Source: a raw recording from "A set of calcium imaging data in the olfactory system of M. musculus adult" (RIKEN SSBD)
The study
In vivo two-photon GCaMP imaging of the adult mouse olfactory system, from sensory neurons to mitral/tufted (M/T) cells, comparing activity during nasal airflow and during odors at several dilutions.

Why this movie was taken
It is one trial of a concentration series that also has blank trials and benzaldehyde-mixture trials. The mouse is tracheotomized, with artificial sniffing, one cycle per 0.6 s (inferred). M/T cells of the olfactory bulb (dendrites in glomeruli, inferred) express GCaMP3, brighter when calcium rises. The odor is a mixture containing valeraldehyde, 1:300 (inferred from the file label; proportions unknown). Stimulus times are not recorded; odor onset at about 55 s is inferred from sampled trials of the series, and its end is unknown. Both panels show the same 509 x 24 µm strip, 0.66 µm per pixel. Top: gray fluorescence, lightly smoothed. Bottom: dF/F against the mean of 48-53 s, blurred 4 µm: black no change, red +30%, yellow +80%, white +150% or more, blue -25%, cyan -50%. Detector offset is not subtracted; motion and bleaching are not corrected. 207 frames, 0.106 s apart, each the mean of 3 scans, cover 48.0-69.8 s of a 73 s recording.

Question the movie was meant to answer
Does M/T-cell calcium change during this odor trial, and if so where in the strip, when, in which direction, and with any relation to the sniff cycle?

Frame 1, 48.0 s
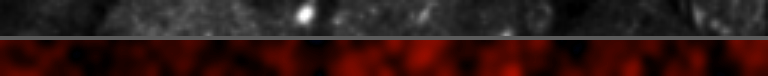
Mitral and tufted (M/T) cells, the output neurons of the olfactory bulb, are being filmed through GCaMP3, which brightens as their calcium rises. Each cell typically sends one apical dendrite into one glomerulus, where sensory axons sharing an odorant receptor release glutamate onto it, while periglomerular and short-axon cells, along with granule cells deeper down, inhibit M/T cells. An odor can therefore excite some glomerular territories and suppress others. In other work, airflow alone also drives many sensory neurons mechanically, giving M/T cells a sniff-locked rhythm before any odor arrives. Here the tracheotomy separates nasal airflow from breathing, and the trial asks how the valeraldehyde mixture alters that ongoing activity.

The cells are now in their pre-odor state. Finely textured patches of labelled neuropil, probably dendritic tufts in several glomeruli, are separated by dimmer gaps; a small ring with a dark centre may be a cell body whose nucleus excludes GCaMP3, and one compact, very bright spot could be a strongly expressing cell or process. Calcium sits modestly above the 48-53 s mean in patches, mostly under about +30% and strongest in the mid-strip neuropil. This could be one phase of airflow-driven activity, but a single frame cannot separate that from noise, motion or early bleaching.

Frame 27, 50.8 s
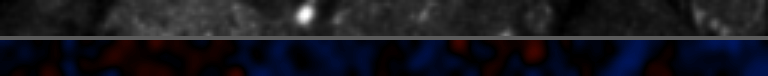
The M/T cells show a steady sniff-locked rhythm and no lasting change. Before odor, their calcium rises and falls about every 0.6 s, peaking near 48.5, 49.1, 49.7, 50.2 and 50.9 s, as expected if each artificial sniff drives a little sensory input through the glomeruli. The swing is largest in mid-strip and far-end neuropil, from about -10% to +13%. The elevation at the start belongs to this rhythm, on top of a slow fall of a few percent that could be bleaching. Neighbouring territories are not in exact step: the dim tissue beyond the ring peaks about 0.1 s after the mid-strip and the broad textured neuropil slightly after it. That explains why the broad neuropil can still be raised at 50.4 s when the mid-strip has already fallen, and it suggests different sniff phases among glomeruli.

The bright spot swings by only about 2%, which argues against laser power scaling everything. The tissue shifts sideways by only a small fraction of a micrometre, so the different phases are unlikely to come from sideways movement; slight focus shifts at the sniff rhythm remain possible.

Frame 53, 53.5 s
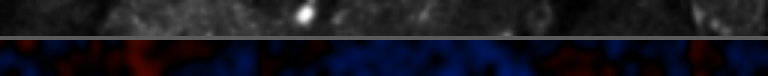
The M/T cells stay in their airflow-driven baseline state, and their dendritic calcium keeps the same 0.6 s beat. Mid-strip neuropil peaks near 50.9, 51.5, 52.0, 52.7 and 53.3 s and falls between, from about +4 to +8% down to about -10%. The dim tissue beyond the ring follows about 0.1 s later each time. At 53.5 s the near side of the broad tuft is still slightly raised while mid-strip neuropil has already dropped, which fits this small difference in sniff phase rather than independent activity.

The beat matches the artificial sniff cycle, so mechanical or residual-odor drive of sensory neurons by each airflow pulse is the likely source. Breathing cannot supply the airflow here because of the tracheotomy, although pulse-linked brain motion could add to the signal. The dim tissue swings about half as much as the mid-strip, as expected if it receives less airflow drive, though unsubtracted detector offset would also shrink dF/F there. No territory holds a lasting rise or fall, so there is no sign of an odor response yet.

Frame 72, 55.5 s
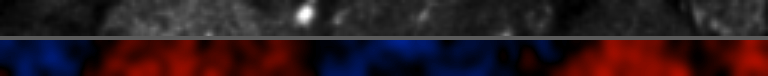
The M/T cells now break out of their shared rhythm, with a pattern that looks like the start of an odor response. Until 55.4 s every territory keeps the 0.6 s sniff beat, with peaks near 53.8, 54.5 and 55.1 s and troughs near 53.6, 54.2, 54.8 and 55.4 s, none deeper than about -11%. Within the next 0.1 s calcium climbs from that trough to about +10% in the broad tuft before the bright spot and +15-17% in the dim tissue beyond the ring and the far-end neuropil. Mid-strip and near end stay at about -5%.

This split argues against a uniform laser or focus change. Probably the first odor-laden sniff has activated receptors feeding some glomeruli, whose axons release glutamate onto M/T dendrites. The rise begins from a sniff trough, as expected if odor enters with the next airflow pulse. The mid-strip level is no lower than earlier troughs, so inhibition is unproven. The dim tissue evidently contains active labelled dendrites. Persistence must confirm the response.

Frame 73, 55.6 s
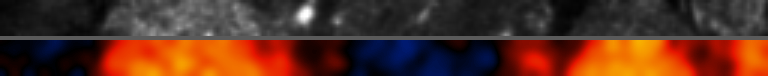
The odor response is now clear: within about 0.1 s, M/T dendrites in selected territories roughly triple or quadruple their calcium gain. The broad tuft before the bright spot climbs from about +10% to +45%, the dim tissue beyond the ring from about +15% to +53% and the far-end neuropil from +17% to +45%, well above any baseline swing noted so far. A small patch around the ring reaches about +25%.

The broad tuft brightens almost as a unit across its roughly 100 µm width, with a steep edge toward the near end, as expected if it is one glomerulus whose sensory axons share a receptor. Glutamate from those axons is probably depolarizing many dendrites together and opening their calcium channels; GCaMP3 lags, so the underlying firing probably rose faster still.

Mid-strip neuropil stays slightly below the mean, so it is either not driven or weakly inhibited. The near end drifts back to baseline, which weakens any case for suppression there. Whether the rise outlasts one sniff remains to be seen.

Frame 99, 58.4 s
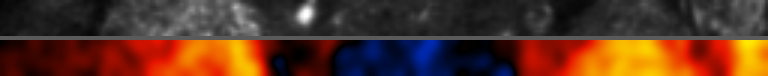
The odor response outlasts several sniffs, and M/T dendrites in different territories follow different time courses. The broad tuft doubles its fluorescence by 56.0 s. Its near side peaks near +100% at 56.3 s and its far side near +130% at 56.7 s; by 58.4 s they have fallen to about +25% and +55%. Since the loss is graded across the tuft rather than stepped, dendrites within one glomerulus may be fading unequally, though two adjoining glomeruli remain possible. Receptor adaptation, presynaptic inhibition and local feedback inhibition could all cause the decline. In other mice, glutamate release onto these dendrites itself fades faster at higher odor concentration (PMC8059884).

The dim territory and far-end neuropil instead hold near +65-95%, swinging with each sniff. The near end rises by about +20% at each sniff from 56.3 s.

Mid-strip calcium averages slightly below baseline, and its core reaches about -15% at 56.6 s. In a blank trial of the same mouse most territories also rise from about this time, from residual odor or changed airflow, but peak at only +40-60% and take the mid-strip to +30%. So the strong, selective part is odor-specific, and the flat mid-strip may mean its drive is weakly suppressed.

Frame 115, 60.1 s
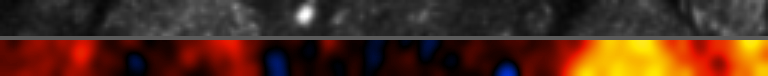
The M/T responses now separate: dendrites in the broad tuft lose most of their elevation sniff by sniff, while those in the dim territory beyond the ring stay strongly active. The tuft's sniff peaks fall from about +30% to +10% on its near side and from about +60% to +30% on its far side by 59.8 s. The dim territory holds between about +60% and +88%, and the near end grows slightly, to +27%. A general fading of odor would not easily explain this split, so sensory adaptation or local inhibition probably acts more strongly on the tuft's input; in other mice, habituation to prolonged odor was mainly peripheral (PMC4585128).

Every territory still beats at 0.6 s, so sniff-locked drive persists through the response, but its timing has changed. The tuft now peaks at about 58.5, 59.1 and 59.7 s, roughly 0.13 s before the mid-strip, whereas before odor it peaked slightly after it. The dim territory has moved earlier too, by a similar amount. Odor probably recruits the sensory neurons earlier in each airflow pulse than airflow alone; a changed response shape could contribute. A blank trial shows no such lead, which fits an odor effect. Mid-strip calcium rises to baseline or above at each peak, so sustained inhibition there is not shown.

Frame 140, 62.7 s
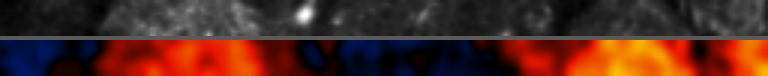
The M/T dendrites of the broad tuft switch back on after their response has run out, just as the other territories lose drive. Tuft calcium sinks to baseline by 61.3 s and reaches its minimum near 62.0-62.1 s, with the near side at about -7%. Between 61.6 and 62.1 s the dim territory beyond the ring falls from about +75% to +34%, the far-end neuropil from about +57-65% to +27%, and the near end from about +17% toward baseline. Then the tuft returns, far side first, to about +8% and +23% at 62.3 s and +22% and +35% at 62.7 s, while mid-strip and near end dip below the mean.

The common fall probably marks the end of odor delivery, since calcium also drops near 61.3-62 s in a blank and three benzaldehyde-mixture trials of this mouse. The tuft's return then looks like release: as odor thins, its sensory input may recover from desensitization or depolarization block, or local inhibition may lift. The dim territory does not shut off and is already back near +67% at 62.3 s, perhaps because odor lingers in the nose. The tuft's earlier loss was therefore reversible, which argues against bleaching as its cause.

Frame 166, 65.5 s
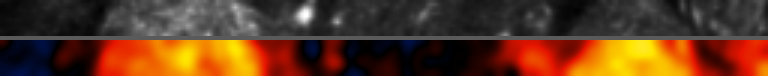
The M/T dendrites of the broad tuft build a second strong activation, one sniff at a time. Each sniff peak is higher than the last: near and far sides reach about +38% and +55% at 62.9 s, +55% and +72% at 63.4 s, +63% and +79% at 64.1 s, and +70% and +85% at 65.2 s, below the first peak. The climb takes about 3 s, against 1 s for the first. Between sniffs the tuft falls by about 25-30%, far more than during the first response, so it is following individual airflow pulses again.

Gradual recovery with strong sniff-following fits sensory input returning as odor thins. In other work sustained depolarization can silence mouse sensory neurons, at least when their cAMP buffering is reduced (PMC7198493). Fading local inhibition could look similar; renewed odor delivery is unlikely, because the return is also seen in benzaldehyde-mixture trials, weaker at higher dilution, and is absent from a blank.

The dim territory peaks near +85% at almost every sniff, with troughs near +50-60%, and far-end neuropil swings between about +25% and +55%. Mid-strip and near end only beat around baseline, so neither is suppressed lastingly nor drawn into the tuft's return.

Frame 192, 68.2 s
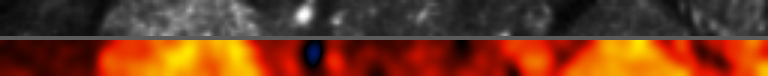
The M/T dendrites stay activated in the same territories, but the response has passed its second maximum and begins to fade. The broad tuft's sniff peaks decline steadily, from about +73% and +85% on its near and far sides at 65.9 s to about +51% and +61% at 68.2 s, and the dim territory beyond the ring falls with it from +80% to +62%. Residual odor clearing from the nose would produce such a shared, slow decline; adaptation is also possible.

The 0.6 s sniff beat rides on this decline everywhere. It is large in the responding territories, about 20-35%, and smaller in the mid-strip, about 10-16%, and near end, about 5-9%, which swing around or slightly above baseline. Airflow-linked drive therefore reaches responding and non-responding glomeruli alike, and is amplified where residual odor or excitability is higher. The tuft's lead over the mid-strip, present while it faded earlier, has now almost gone, and the dim territory again peaks slightly after the mid-strip. That return toward the pre-odor order fits a weakening odor drive.

The small dip flanking the bright spot is probably slight tissue displacement.

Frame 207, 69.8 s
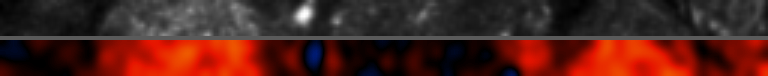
The M/T dendrites are still activated when the movie ends, with the sniff rhythm riding on a slowly fading plateau. Calcium in the broad tuft and the dim territory beyond the ring falls to about +30-42% at 68.5 s, peaks at about +53-65% at 68.8 s, falls to +30-37% at 69.2 s, peaks at +48-64% near 69.5 s and falls to +27-34% at 69.8 s. This is the 0.6 s sniff cycle.

Mid-strip and near-end dendrites swing in step, from about baseline to +21% and +13%, and the bright spot hardly changes. The swing is thus two or more times larger in the tuft than in the near end. Airflow-driven input, boosted where glomeruli remain excited, explains this better than a uniform change, although small rhythmic focus shifts could add to it.

The final fall is mostly a sniff trough, only slightly lower than the one before, so calcium has not returned to baseline. This trial shows strong territory-specific excitation from about 55.5 s, a reversible loss in the tuft, and a second activation that outlasts the probable end of odor by 8 s, but no convincing sustained inhibition.

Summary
M/T cells receive glutamate from sensory axons in their glomeruli, while local interneurons restrain them. GCaMP3 reports the resulting dendritic calcium, though more slowly than the firing. From 48 to 55.4 s, calcium beat at 0.6 s around baseline in every territory, probably driven by each airflow pulse. At 55.5 s it began rising in the broad tuft before the bright spot, the dim territory beyond the ring and the far-end neuropil. The tuft peaked near +100-130% at 56.3-56.7 s and fell to baseline by 61.3 s, while the dim territory held at about +60-95%. Near 61.6-62.1 s the dim territory, far end and near end dropped together, probably as odor delivery ended, and the tuft then returned, peaking at +70-85% by 65.2-65.9 s before fading slowly. The sniff beat continued throughout, and during the first response the tuft's beat came earlier in the cycle. At 69.8 s the tuft and dim territory were still raised, near +30% at a sniff trough. Desensitization, depolarization block or inhibition could explain the tuft's temporary loss; the movie cannot separate them.

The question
Largely answered. M/T calcium clearly changes: selective excitation begins at 55.5 s in the tuft, the dim territory, the far end and around the ring, with a weak rise at the near end. The mid-strip stays near baseline apart from brief dips in its core, so a uniform laser or focus change is unlikely. Lasting inhibition is not shown, although in a blank trial of this mouse the mid-strip rose by up to 30%, so odor may hold its drive down. That blank also rose by up to 40-60% in most responding territories between about 55.5 and 61.7 s, from residual odor or changed airflow, but without the large selective peak, the tuft's loss or its return. The sniff relation is clear: all tissue territories follow a 0.60 s cycle, before, during and after the response. The tuft peaks about 0.04 s after the mid-strip before odor, about 0.13 s before it during odor, and almost with it afterward. No sniff signal was recorded, so absolute phase is unknown, and small rhythmic tissue motion may add to the swings. Odor onset and end are inferred from calcium, not recorded.

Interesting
1. The tuft loses its response during odor and regains it just after the probable odor end, while the dim territory stays active. The same return appears in benzaldehyde-mixture trials, weaker at higher dilution, and is absent from the blank. Strong odor may silence its sensory input, which recovers as odor thins. I am confident of the pattern, but not of the cause. Recording odor concentration and imaging sensory axon calcium would test this; blocking GABA-B receptors would test presynaptic inhibition.

2. Odor shifts the tuft's sniff peak earlier by about 0.17 s relative to the mid-strip. The shift is also present in benzaldehyde-mixture trials, smaller at higher dilution, and almost absent from the blank. Timing within the sniff could therefore carry odor information even while calcium level is falling. Confidence is moderate, because one trial per dilution was compared; repeats with a recorded airflow signal would decide.

3. The tuft's far side outlasts its near side at 58.4 s and leads the recovery from 62.2 s, but the change across the tuft is gradual. Dendrites within one glomerulus may adapt unequally, or two glomeruli may overlap. Confidence is moderate; anatomical stacks and single-receptor odors could decide.

4. The far-end neuropil drops near 62 s and then stays at about half its former level, while the dim territory stays high. In the 1:900 benzaldehyde-mixture trial both fall much further. Odor lingering in the nose may keep driving the more sensitive glomerulus. Confidence is low to moderate; longer recordings and several concentrations would test it.

